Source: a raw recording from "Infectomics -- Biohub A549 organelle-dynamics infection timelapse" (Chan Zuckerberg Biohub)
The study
Live A549 human lung adenocarcinoma cells carrying fluorescent reporters were filmed in 3D on Mantis, a correlative label-free and light-sheet microscope. One well each was uninfected (B2), dengue virus at MOI 5 (B3) and Zika virus at MOI 5 (B4), with 81 fields per well. The collection documents organelle and cell dynamics with and without infection.

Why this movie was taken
It is one field of the uninfected control (no virus or vehicle added), not chosen for what it shows. Left panel: fluorescence, green = CAAX-mScarlet (plasma membrane), magenta = H2B-IFP (nucleus). Right panel: label-free phase of the same field, one plane. 0.260 µm per pixel; 11 frames, 120 min apart, from 5 h to 25 h after the other wells were infected (taking the archive's 'hours post perturbation' as the first frame). Fluorescence is a projection that may not span the full cell depth, shown with gamma 0.7 and fixed contrast; the brightest parts can saturate. Bleaching, drift and focus are not corrected. Two hours between frames can hide fast events and make cells hard to follow. Fields of one well may overlap, so they are not independent replicates.

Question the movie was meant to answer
How do the membrane, nuclei and label-free appearance of uninfected cells behave over this period, as a reference for the infected wells?

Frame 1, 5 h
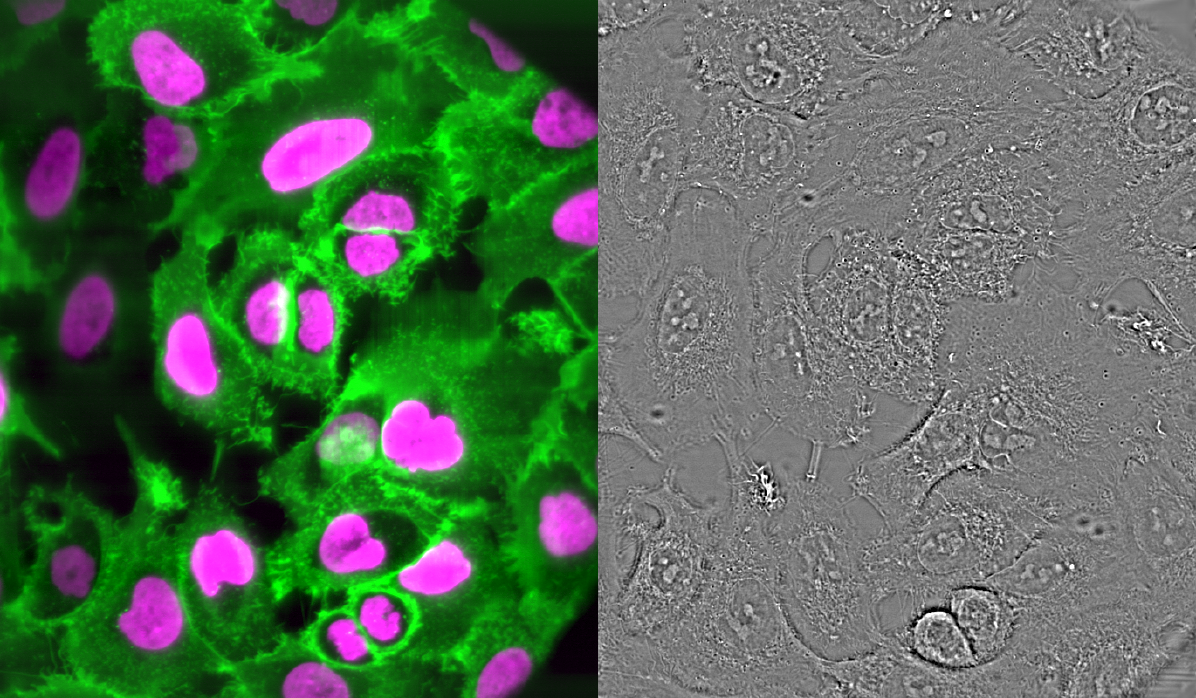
These are A549 cells, a lung adenocarcinoma line of alveolar epithelial origin that spreads as a flat, adherent sheet, crawls and divides, typically about once a day. The CAAX motif is lipid-modified, which anchors mScarlet to the inner face of the plasma membrane, so it outlines cell edges, protrusions and folds; H2B-IFP is built into nucleosomes and follows chromatin. Phase adds nucleoli and cytoplasmic granules without a label. With no virus added, the movie sets the baseline for growth, movement, division and death against which dengue and Zika effects can be judged.

At 5 h the sheet is nearly confluent and proliferating. Near the bottom, two small, rounded cells with compact nuclei sit pressed together and stand out in phase, probably daughters that have just divided and not yet respread. Two flatter pairs in the centre share a bright membrane between close nuclei, which suggests slightly older sisters. Most other cells are well spread, with interphase nuclei, clear nucleoli and fine membrane projections at their borders; some nuclei are notched or lobed. Reporter levels vary widely: the large cell at left has a normal-looking nucleus and granular cytoplasm in phase but almost no CAAX signal, so not every dark area is bare substrate.

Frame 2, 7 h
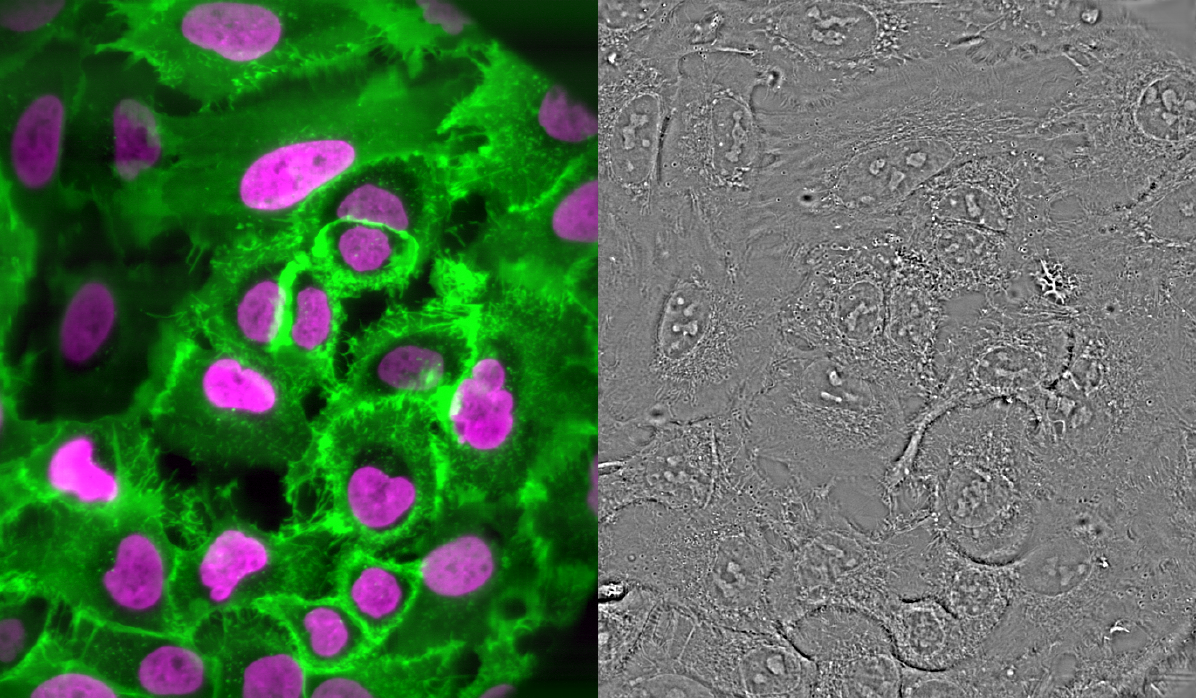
The sheet is rearranging by crawling and respreading, with no new mitotic figure visible. The two rounded cells near the bottom have flattened: they have lost their strong phase edge, and their nuclei have grown rounder and moved apart. This supports the earlier reading of recent daughters re-entering interphase and rebuilding adhesions. The two central pairs remain together, their shared membrane still bright, probably because it stands tall between closely packed cells.

Around the central gap, the cell on its upper side has turned its nucleus and spread a broad, smooth lamella into the opening, while its neighbours extend fine projections there. To the right, a cell whose nucleus has shifted up and right trails a long process in phase, probably a retraction tail still attached at the rear. The lobed nucleus beside it has moved too and is more deeply divided, perhaps squeezed by neighbours. A bright nucleus at left probably belongs to a cell that crawled in from the edge. Many nuclei show dimmer H2B; bleaching or focus could explain this, so it need not mean chromatin loss.

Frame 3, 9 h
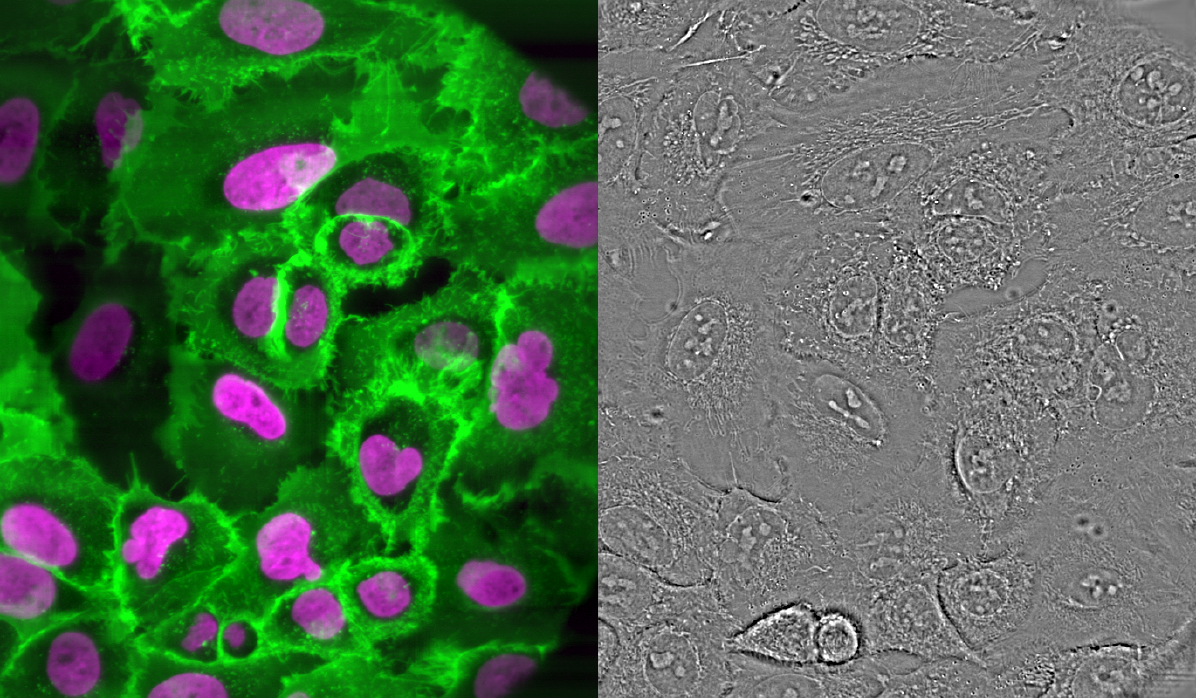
The sheet is closing some of its openings by cell spreading, but not all. Below the centre, where bare patches were bridged only by fine projections at 7 h, a cell now pushes a broad lamella with a fringed edge up toward the large central cell and covers them; actin polymerization probably drives it, though actin is unlabelled. The gap beside the central pair has instead grown into a long slit of roughly 100 µm², as the two pairs and the cell below it have not met. The long process to the right is gone and its likely owner has moved farther up, supporting a retraction tail that has detached.

Near the bottom, two small, rounded cells with small nuclei now stand out in phase. They are probably new daughters, but no mitotic plate was caught, the parent cannot be traced and H2B is not strikingly bright, so detaching or dying cells remain possible. Respreading would favour division.

The right-hand nucleus stays lobed as it moves, so passing compression alone is a weaker explanation; a stable shape defect is possible. Both central pairs remain joined.

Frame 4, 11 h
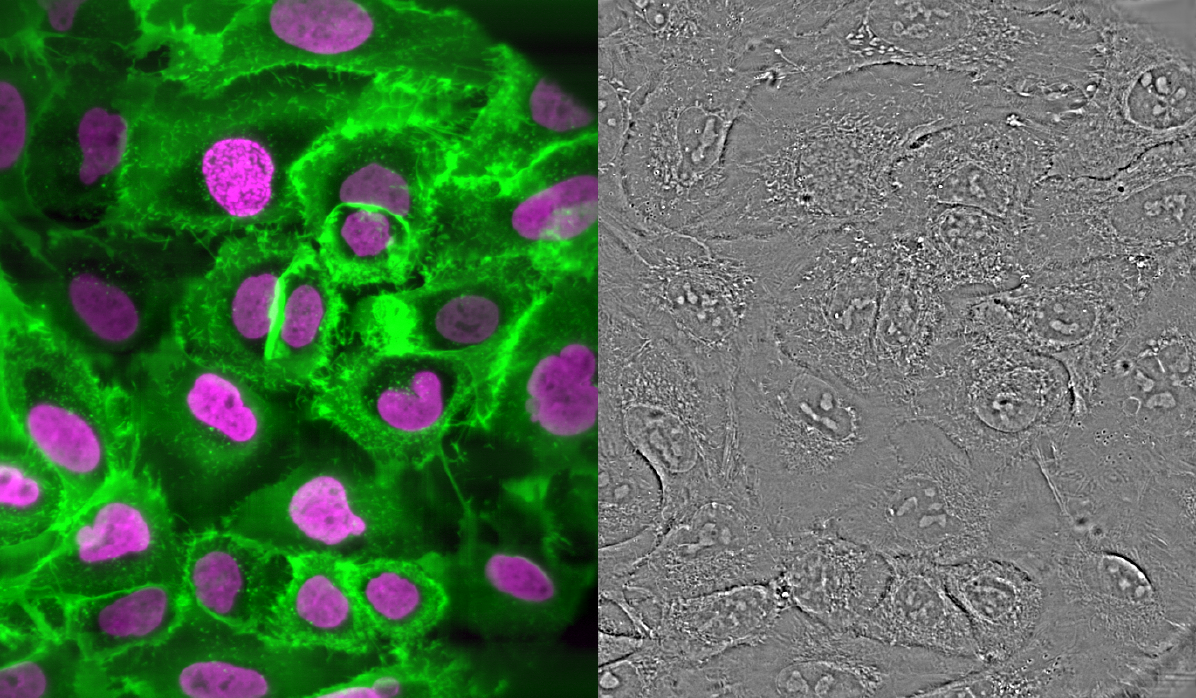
The long cell above the centre is entering mitosis. Its oval nucleus has become rounder, H2B has resolved into dense, bright clumps, and its nucleoli and clear nuclear outline are gone in phase. Together these fit late prophase: in dividing cells generally, condensin compacts chromosomes while CDK1 activity shuts down nucleolar transcription. The cell is still flat, so full mitotic rounding has not happened; whether the envelope has broken down cannot be judged.

The two small, rounded cells near the bottom have respread, and the two larger, separated nuclei there are very probably theirs. This favours division over the death or detachment left open at 9 h.

The slit beside the central pair is now largely covered, with a dense CAAX patch that is probably ruffled or folded membrane from the cell moving in. Below it, the cell with the notched nucleus has pulled in its lower end, leaving a thin retraction fibre; its nucleus has bent further, perhaps under the strain of turning. Both central pairs persist.

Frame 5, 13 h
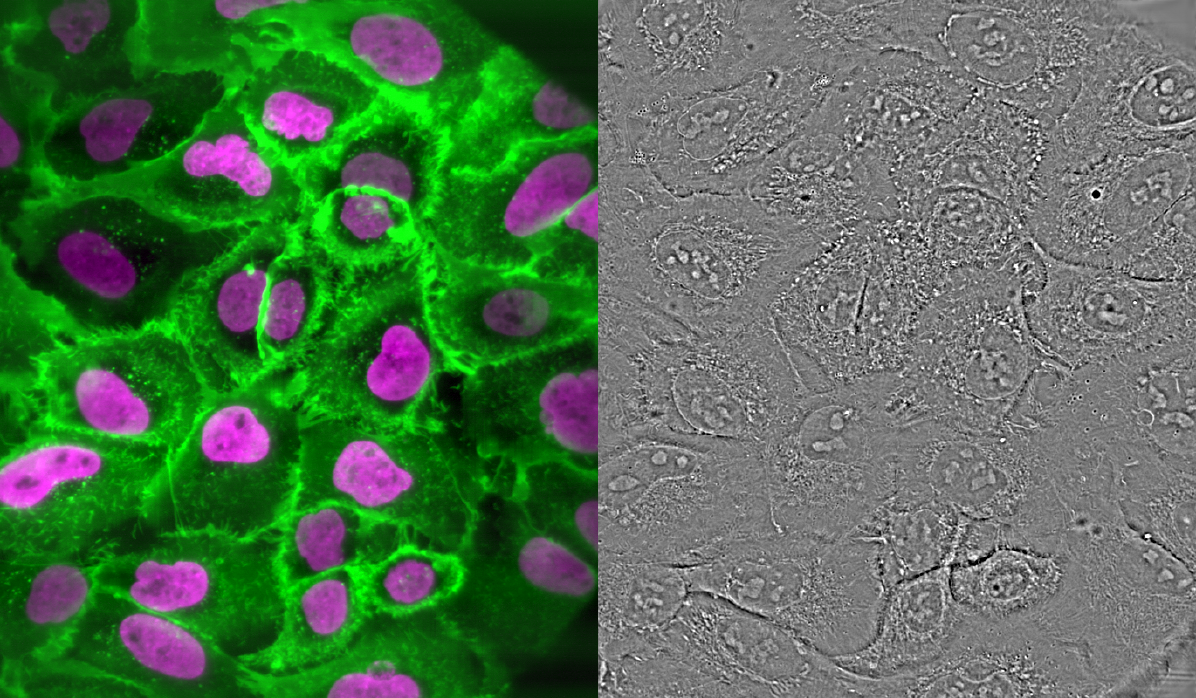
The prophase cell above the centre has very probably completed division within this two-hour gap. In its place lie two smaller nuclei with bright H2B and irregular, lobed outlines, set apart in separate, already flattened cells. Phase shows nucleoli in both, so the daughters have probably rebuilt their envelopes and restarted nucleolar transcription. The lobing fits early G1, when envelopes reseal around chromosome masses that have not fully decondensed and rounded up. Metaphase, cleavage and any rounding fell between frames.

Below the central pair, the notched-nucleus cell has probably moved up and spread over the former slit; the dense CAAX patch there is gone, fitting a transient ruffle or fold. Its notch is shallower, supporting reversible deformation by mechanical strain. The cell to its lower left has spread too, and neighbours now meet along fringed borders, though small gaps remain on the right.

Near the bottom, one small cell has drawn in, with a strong phase edge but an interphase nucleus, so contraction is likelier than mitosis. Both central pairs persist.

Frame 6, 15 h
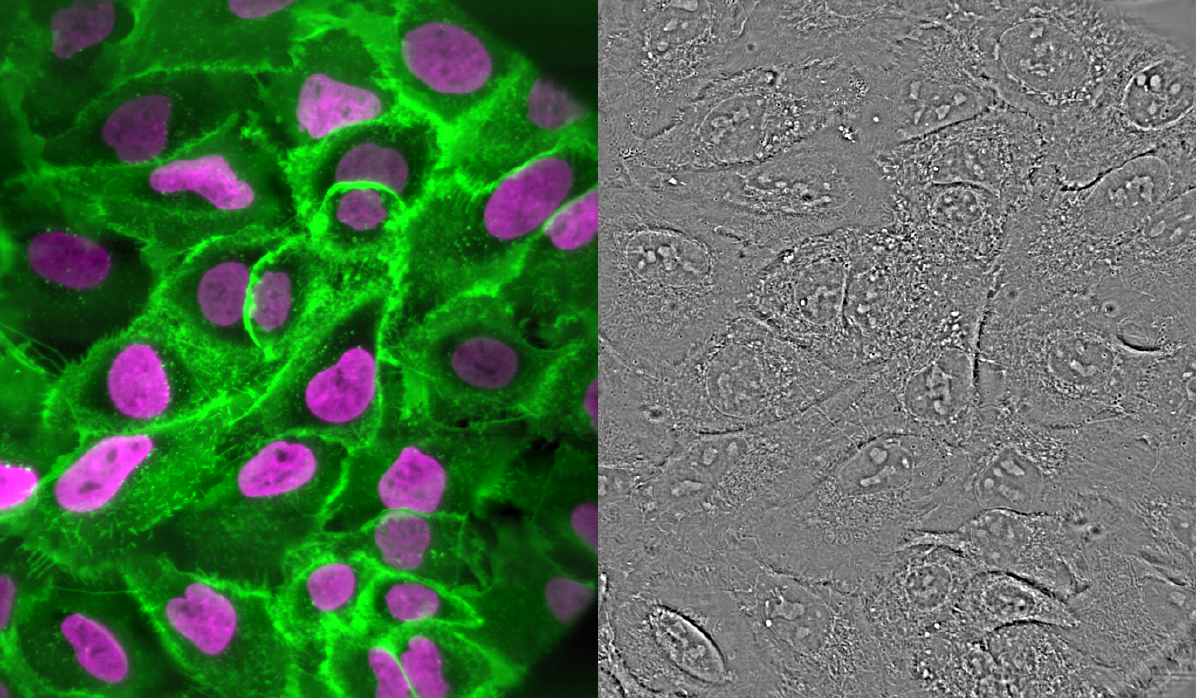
The two daughters above the centre are progressing through early interphase and parting. The right daughter's nucleus has become smoother and more triangular, while the left one's is still lobed and has stretched lengthwise with clear nucleoli in phase. Chromatin has probably kept decondensing, but spreading and crawling may now be shaping that elongated nucleus.

In the lower-left central pair, the shared membrane has changed from nearly straight to a deep curve around the right nucleus, whose facing edge is crinkled; the other pair already looked similar. Unequal cortical tension or one cell overlapping its neighbour could explain this, but the projection cannot separate them.

Below, the notched-nucleus cell has shifted left and elongated, and a long continuous border replaces the fringed edges and small openings. Near the bottom, the drawn-in cell has lengthened into a spindle with an interphase nucleus, supporting contraction and motility over mitosis. The cluster around it has rearranged, but individual identities are uncertain; no mitotic figure is visible.

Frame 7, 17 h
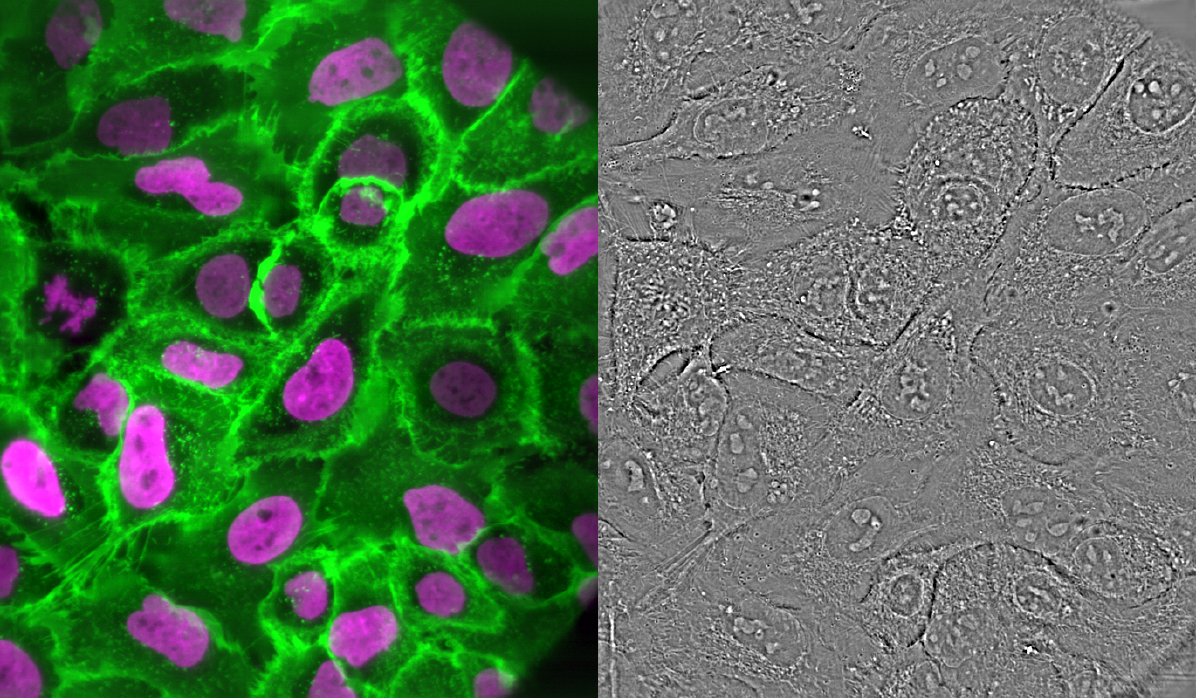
The cell at left that shows almost no CAAX signal has entered mitosis. Its H2B has collapsed into a small, ragged mass with projecting chromosome arms, and phase no longer shows a nuclear outline or nucleoli there, fitting prometaphase after envelope breakdown. Chromosomes are not aligned, but a projection cannot show whether this is normal congression or a spindle fault.

The cell just below it has probably divided between frames. Its single nucleus, mottled and without clear nucleolar holes at 15 h, has given way to two smaller nuclei on either side of its former position, one elongated and one notched. An immigrant from the edge remains possible. Beside them, the bright-nucleus cell has turned and withdrawn its lower-left side, leaving a fan of probable retraction fibres.

The earlier daughters above the centre keep separating; the right nucleus is now a smooth oval, but the left has narrowed into two lobes, so its shape is not simply recovering from mitosis. Both central pairs persist.

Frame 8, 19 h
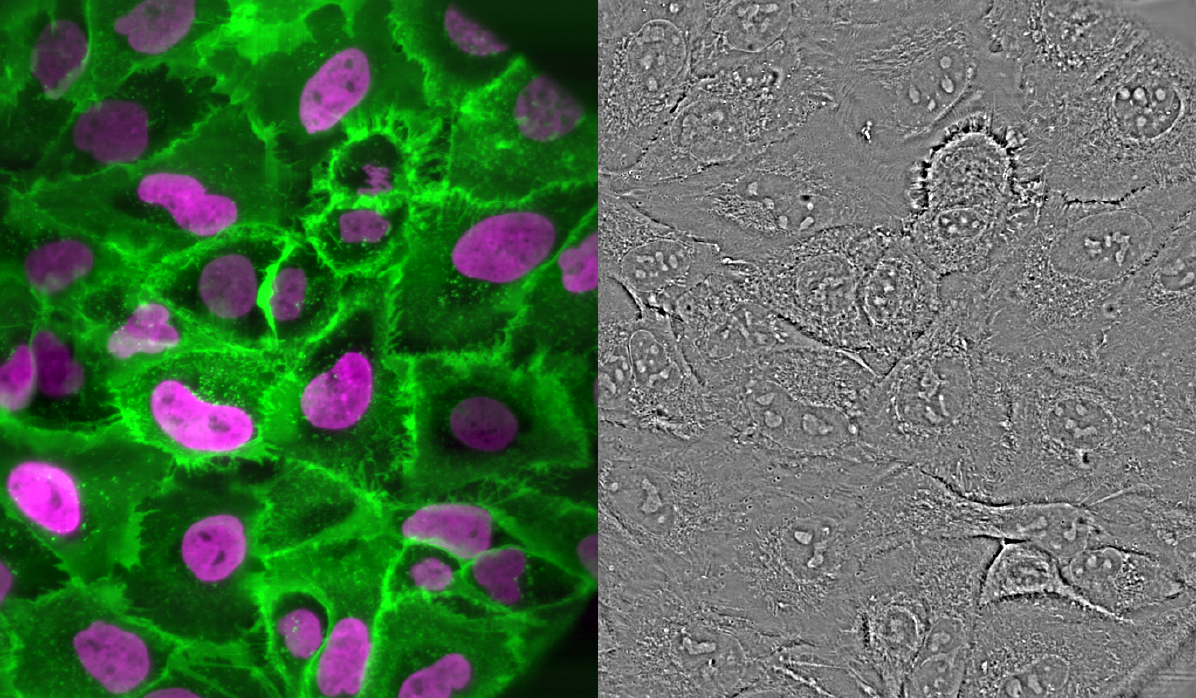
The upper cell of the upper-right central pair has entered mitosis. Its H2B has condensed into a small, bar-like mass, and the cell has rounded up, with a strong phase edge and a fringe of probable retraction fibres. This fits late prometaphase or metaphase; striping across the chromosomes, perhaps from movement during imaging, hides their exact alignment. Its partner keeps an interphase nucleus with nucleoli, so if they are sisters, their cycles have diverged.

The low-CAAX prometaphase cell has probably divided: its chromosome figure is gone, and dim nuclei with nucleoli lie above and below its former site. Neighbours moved too, so the pairing is uncertain, but a prolonged arrest is unlikely.

The bright-nucleus cell has crawled up and right, losing its fibre fan. Its nucleus has bent around a cluster of CAAX puncta that already lay beside it at 17 h. They coincide with a field of granules in phase and glow faintly in the far-red channel too, which plasma membrane does not, so endosomes or lysosomes near the centrosome are likelier than Golgi. The lower-left pair's membrane has straightened again, so that curve was reversible. Near the bottom, a small interphase cell has contracted, leaving tapered processes.

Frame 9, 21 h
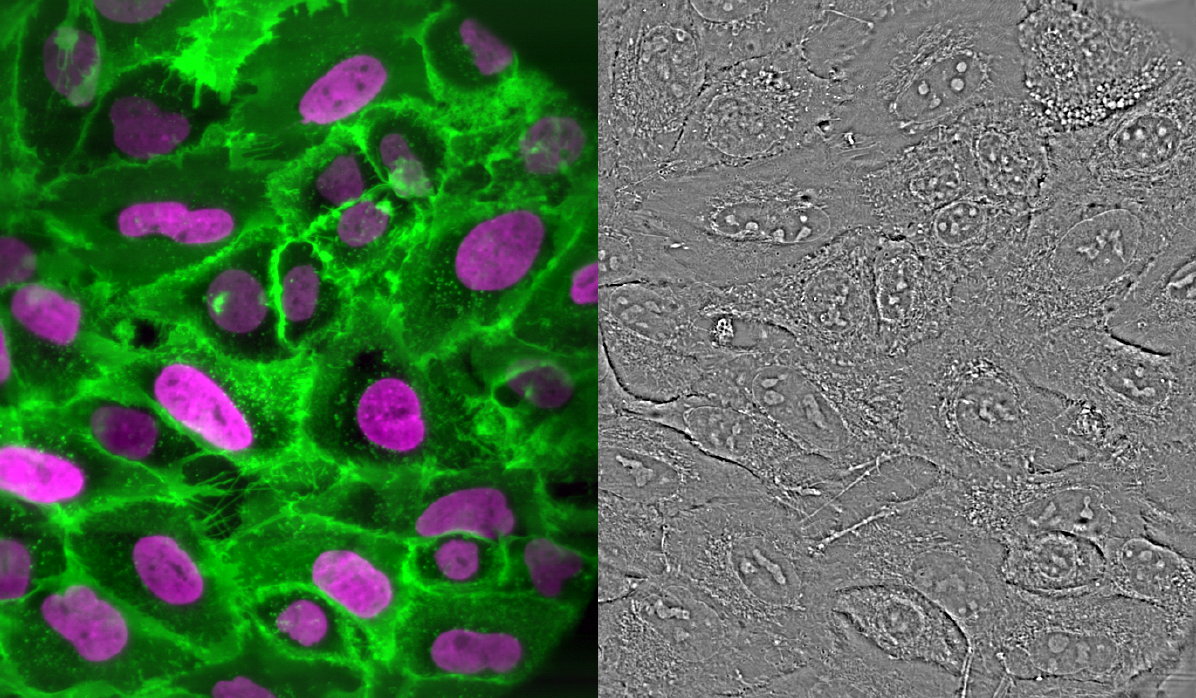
The mitotic cell of the upper-right pair has completed division. Its condensed chromosomes have given way to two small nuclei that already show nucleoli in phase, so the daughters are flattened early-G1 cells with nucleolar assembly under way. This supports the late-prometaphase or metaphase reading and argues against a lasting arrest. The non-dividing partner remains beside them, and bright CAAX borders separate the three.

The bright-nucleus cell has straightened its bent nucleus into a smooth ellipse, although its CAAX puncta still cluster beside it, so that bend was reversible and probably mechanical. Below it, retreating neighbours have reopened a small gap spanned by branching fibres, probably retraction fibres. In contrast, the left daughter of the 11 h prophase cell keeps its two-lobed nucleus.

In the lower-left pair, a compact CAAX patch now overlies the left nucleus, either a surface fold or internal membrane. At upper right, one cell is coarsely granular in phase, with a band of small refractile spheres along its lower margin and an irregular nucleus in which nucleoli are hard to see. Surface blebbing as it leaves mitosis, vacuolation or stress could each explain this; its H2B is not fragmented, so death is not indicated.

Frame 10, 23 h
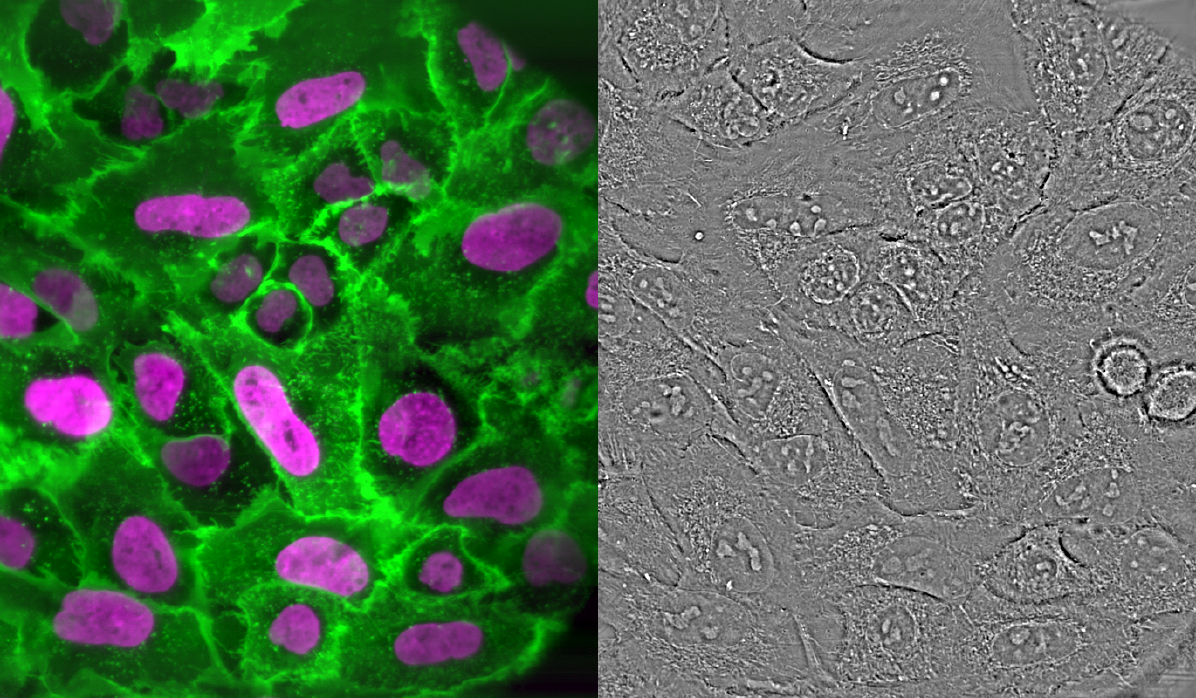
The lower-left central pair has become a trio, so one cell very probably divided between frames. The round left cell is the parent: its large nucleus has given way to two smaller ones, one still beside a CAAX patch and the other inside a membrane ring, and together they carry about as much H2B as it did, while the right nucleus is unchanged. Nucleoli in all three show the daughters are already in interphase.

At right, an interphase cell's nucleus has disappeared, and two touching, strongly refractile spheres occupy its place. Each overlies a compact, bar-like H2B mass about 6 to 9 µm long, the two some 11 µm apart, so this is very probably late anaphase or telophase. The masses look dim probably because most of each rounded cell lies above the projection. Two small nuclei at upper left probably mark another division.

Cells at left have moved inward and the fibre-spanned gap below the bright-nucleus cell is covered, so that opening was transient. The two-lobed daughter's waist has nearly smoothed, so its deformity is not fixed. At upper right the refractile band is gone; a smoother nucleus with nucleoli now faces part of a second one across a thin membrane where one lay before, so that cell has probably divided too, though the field edge cuts both.

